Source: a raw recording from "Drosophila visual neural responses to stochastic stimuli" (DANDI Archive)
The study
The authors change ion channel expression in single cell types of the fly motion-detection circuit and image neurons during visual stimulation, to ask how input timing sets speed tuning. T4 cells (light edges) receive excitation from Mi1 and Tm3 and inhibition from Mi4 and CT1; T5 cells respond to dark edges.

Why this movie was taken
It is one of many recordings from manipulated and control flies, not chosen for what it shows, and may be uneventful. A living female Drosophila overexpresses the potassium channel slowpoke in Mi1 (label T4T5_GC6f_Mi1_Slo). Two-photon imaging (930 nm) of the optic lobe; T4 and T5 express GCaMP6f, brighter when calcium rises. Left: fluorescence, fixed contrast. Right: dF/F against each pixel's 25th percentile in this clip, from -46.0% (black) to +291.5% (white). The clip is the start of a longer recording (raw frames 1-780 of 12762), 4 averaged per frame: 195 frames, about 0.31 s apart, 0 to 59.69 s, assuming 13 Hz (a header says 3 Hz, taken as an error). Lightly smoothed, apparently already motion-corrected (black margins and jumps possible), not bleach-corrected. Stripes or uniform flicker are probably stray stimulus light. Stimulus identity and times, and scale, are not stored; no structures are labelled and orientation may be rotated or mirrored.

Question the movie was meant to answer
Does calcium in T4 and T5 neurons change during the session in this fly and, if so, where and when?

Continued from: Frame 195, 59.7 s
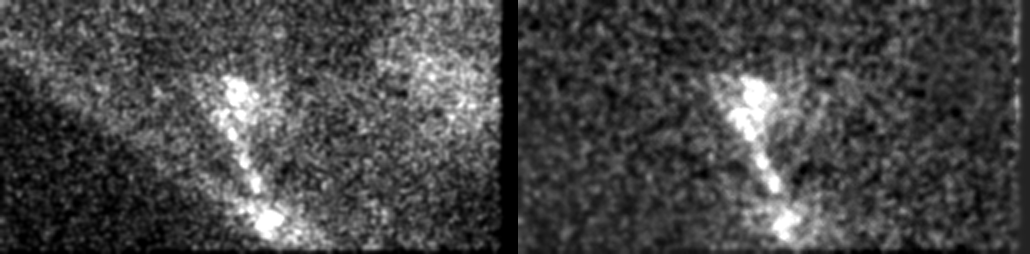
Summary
T4 and T5 neurons turn changing light into direction-selective signals. In general, T4 compares Mi1 and Tm3 excitation with Mi4 and CT1 inhibition for light edges, while T5 handles dark edges. GCaMP6f reports the calcium that enters when these cells are driven.

In this fly the population mostly rested, with five brief episodes starting near 11.1, 22.5, 32.9, 45.8 and 58.2 s. Each fell within a change in stray light outside the tissue: rising in the first, third and fifth, falling in the second and fourth. In the rising-light episodes activity swept along the tissue border and along an inner path together. In the falling-light ones it swept mainly the inner path, more weakly. The third and fourth ran in the opposite direction to the first and second, and the fifth repeated the first 48 s later. Light and dark edges crossing the screen one way and then back, driving successive retinotopic columns, probably explain all of this.

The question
Yes, for this first minute. Calcium rises locally and briefly in inner processes and along the tissue border, and earlier sites recover as the next respond. Examples are 11.1-13.2 s and 32.9-35.4 s, against near-baseline tissue at 0-8, 15-21, 27-32, 37-44 and 50-57 s. The patches step many times farther than the tissue shifts, and the deep neuropil does not dim once stray light is allowed for, so movement is not the main cause, though it may distort fine processes. The slow, uniform rise in dF/F at 13-21 and 37-44 s is stray light, not calcium. Two other flies with slowpoke in Mi1 and a Tm3-driver control respond at nearly the same times, with the same reversals among their clearer responses. The timing is therefore set by the stimulus and not by slowpoke, whose effect this clip cannot show. The stimulus itself is inferred.

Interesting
1. The border responds strongly to rising light and hardly to falling light, a small patch at the field limit does the reverse, and the inner neuropil responds to both. These may be T4 dendrites in medulla layer 10, T5 dendrites in the lobula, and shared terminals in the lobula plate. A wider view of another fly shows similar bands. Confidence is moderate; labelling T4 and T5 separately would test it.

2. A beaded neurite joins the inner tuft to the border patch at 59.7 s, and a similar link appeared at 11.4-11.7 s in the same phase of the cycle. It is probably a T4 axon filled with calcium. Confidence is moderate; sparse labelling with volumetric imaging could trace single cells.

3. Opposite sweeps drive the same places in reverse order. Other work assigns opposite directions to different subtypes and lobula plate layers (PMC6338461), so different cells may lie along one path. Confidence in the reversal is high and in the subtypes low; edges in known directions with layer-resolved imaging would settle it.

